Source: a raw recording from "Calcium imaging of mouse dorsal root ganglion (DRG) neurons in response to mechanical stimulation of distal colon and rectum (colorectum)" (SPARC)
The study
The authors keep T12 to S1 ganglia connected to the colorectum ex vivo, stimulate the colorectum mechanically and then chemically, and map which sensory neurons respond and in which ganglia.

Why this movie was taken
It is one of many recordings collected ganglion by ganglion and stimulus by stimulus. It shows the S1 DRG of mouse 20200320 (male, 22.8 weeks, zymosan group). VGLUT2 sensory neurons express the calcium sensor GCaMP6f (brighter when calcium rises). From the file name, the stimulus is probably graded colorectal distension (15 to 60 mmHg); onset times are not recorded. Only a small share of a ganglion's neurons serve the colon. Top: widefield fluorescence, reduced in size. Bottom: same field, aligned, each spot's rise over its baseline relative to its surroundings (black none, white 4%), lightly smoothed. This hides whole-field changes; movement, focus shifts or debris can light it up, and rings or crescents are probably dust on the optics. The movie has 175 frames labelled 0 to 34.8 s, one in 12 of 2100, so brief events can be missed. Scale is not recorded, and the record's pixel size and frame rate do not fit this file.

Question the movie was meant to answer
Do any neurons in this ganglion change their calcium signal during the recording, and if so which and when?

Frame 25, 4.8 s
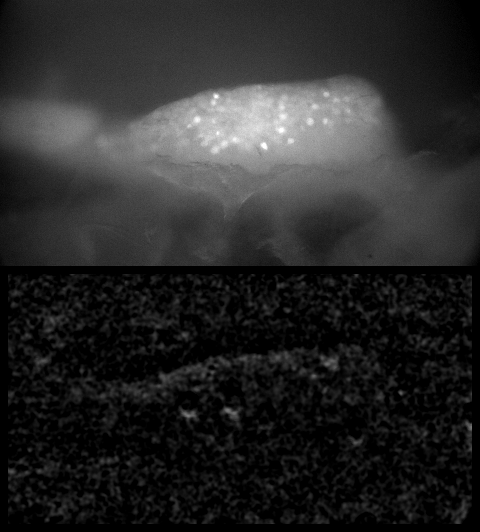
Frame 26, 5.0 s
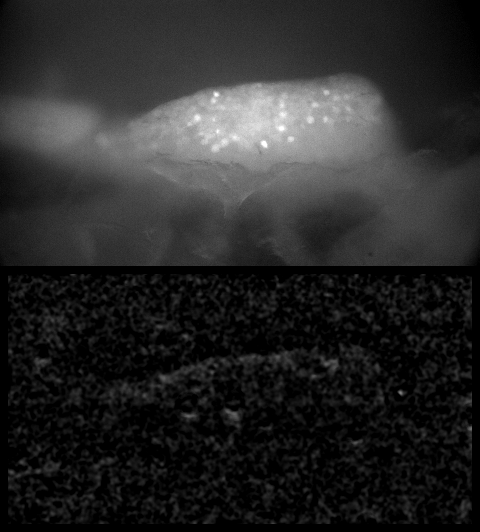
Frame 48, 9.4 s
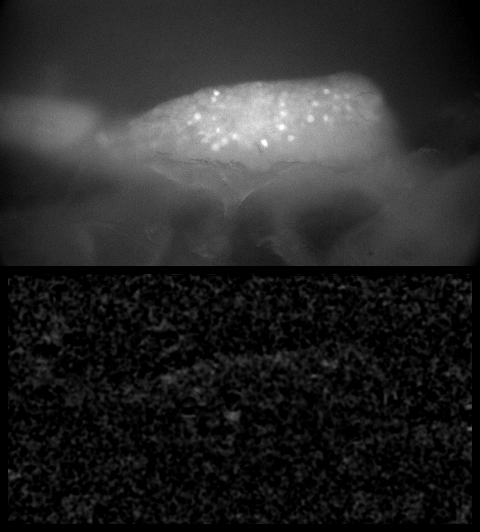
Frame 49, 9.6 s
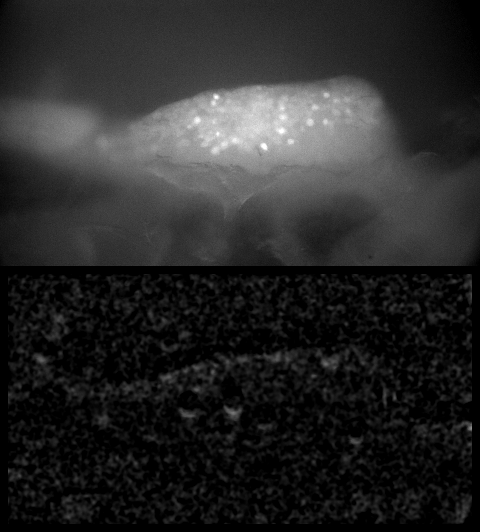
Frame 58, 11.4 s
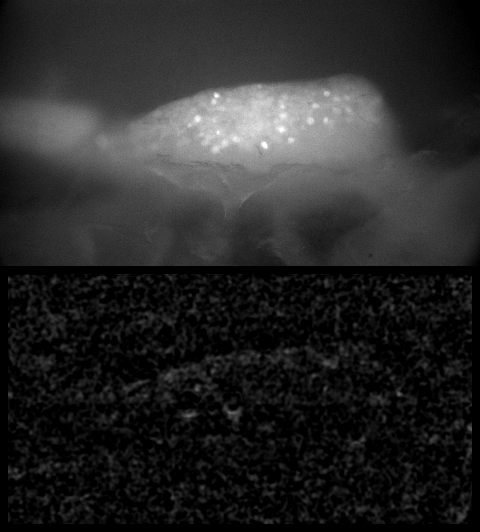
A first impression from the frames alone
Four graded displacements act as an unintended record of the stimulus. Seen: four pulls begin near 4.6, 11.2, 17.5 and 24.0 s. Each is held just under 5 s, and together they grow from about one to more than five soma widths, after which the tissue stays quiet. Known: a similar preparation used four 5 s pressure steps. Inference: the movement marks stimulus onset and offset, which are missing from the record. It also offers an independent check on the time labels, since the recorded frame rate does not fit the file.

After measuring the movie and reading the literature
Ganglion movement tracks four growing colon distension steps
In four of four recordings labelled as colon inflation, from three mice, the image of the sensory ganglion shifts in four roughly five-second steps that tend to grow, so its movement shows about when each inflation probably came; the authors already report such movement and correct for it as an artefact.

No pressure or valve record accompanies these files, so what follows ties movement to the stimulus by timing alone.

In this preparation the colon stays attached to its sensory ganglia, so inflating the gut should tug on them. In the S1 movie the whole field, ganglion, nerve and neighbouring tissue, moves upward four times by 7.7, 13.3, 23.2 and 38.2 px (about 1.4 to 7 soma widths), starting near 4.6, 11.3, 17.5 and 24.0 s and lasting 4.6-4.8 s. It is visible in the deposited images, so alignment or averaging did not create it. The first reader was right about number, order, timing and growth, but the holds creep and the tissue is still 2.5 px off at the end.

The suggested test was whether four steps occur only in distension files. They occur in 4 of 4 such files from three mice, and in 0 of 2 shear files, both from this ganglion. The second S1 file repeats the trace 0.6 s later (r=0.999). The T13 and L6 files look still because they were aligned before deposit, but the black border that alignment left at the edge keeps the record: its changes match the main trace at r=0.953 and 0.934, against at most 0.225 for shear. L6 is the weakest case: its first step is barely detectable and its border does not close after the fourth. Matching dust positions and a misfit well above noise suggest that the two S1 distension files are separate trials on one camera.

Movement is only an approximate clock. In T13 a cell brightens several tenths of a second before movement is visible, and onsets differ between files by up to about 4.4 s. Shear also moves the ganglion, so the four-step timing, not movement itself, is the signature. If the steps were 5 s, the eight S1 holds imply 53-58 frames/s, closer to the record's 60 at the sharpest edges but matching neither 60 nor the paper's 50. That check assumes the step length and is weak.

Little of this is new. The method paper, PMC7991386, reports movement of up to 50 micrometres at 60 mmHg, and by its caption Figure 3C plots the shifts during a typical distension protocol. The authors' program drove the valves, so they presumably knew the timing. What remains is practical: approximate timing for deposited files that lack it, and a warning that dust and movement produce 2-3% step-like fluctuations at cell positions. In the main movie 0 of 42 bright spots responded above 4.5%, where implanted 5% transients were found in 41 of 42; smaller responses remain possible.

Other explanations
1. Stage movement or refocusing unrelated to the stimulus (about 4%). For: rigid translation of the whole field. Against: same spacing in 3 mice and 3 ganglion levels, in neither of 2 shear files; sharpness constant.
2. Spontaneous gut or muscle contraction (about 3%). Against: release spacing of 6.48, 6.56, 6.44 s in one S1 file and 6.47, 6.56, 6.43 s in the other fits a program. Contraction evoked by distension could shape creep; untested.
3. Tracking or display artefact (under 1%). Against: visible in raw frames; six of six regions agree.
4. The two S1 distension files are one stimulus on two cameras (about 5%, lowered after). For: 0.6 s constant lag; the microscope has two cameras; an affine map fits the traces well. Against: that fit leaves 0.44 px residual (max 1.43) versus 0.05-0.065 px noise; the dust pattern matches at zero offset (r=0.46) while tissue is offset 2 px, as expected for one sensor; the two shear files differ. A jitter comparison was inconclusive because the jitter is rhythmic. If this rival is true the independent count is 3 of 3 distensions.

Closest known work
Nearest: PMC7991386, opened. Same laboratory, preparation and steps; plots displacement during a distension protocol and corrects it as an artefact. Left as new: using the shift, or the border left by alignment, to time the stimulus in deposited files. The shift here probably exceeds its stated 50 um: 38 px is about 7 soma widths, over 70 um even for 10 um cells (inference; no scale).
PMC6513768, opened: same 5 s steps; says movement must stay within a few microns; no displacement trace in the passages read.
Other hits of searches 14, 15, 19, 20, 28, 29: titles and abstract openings only; none describes displacement as a stimulus record.

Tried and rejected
Tracker limited to 24 px: clipped, replaced. Direct tracking of T13 and L6 found under 0.8 px; rejected as evidence of absence because black borders show prior alignment. A first lag search on L6 stopped at -1.2 s and found only r=0.56; widening it found -3.2 s. A check failed on a coding error. Calcium as independent proof of timing: L6 cell r=0.22 (2.9% of circular shifts as good, best shift elsewhere), T13 cell r=0.40 (1.1%); both also active between steps, so suggestive at most. Neuronal response in the main movie: 0 of 42 bright spots passed a 4.5% step-locked threshold; implanted 5% and 7% transients were found in 41 and 42 of 42, but 3.5% ones in only 8 of 42, so smaller responses and dim cells are not excluded.

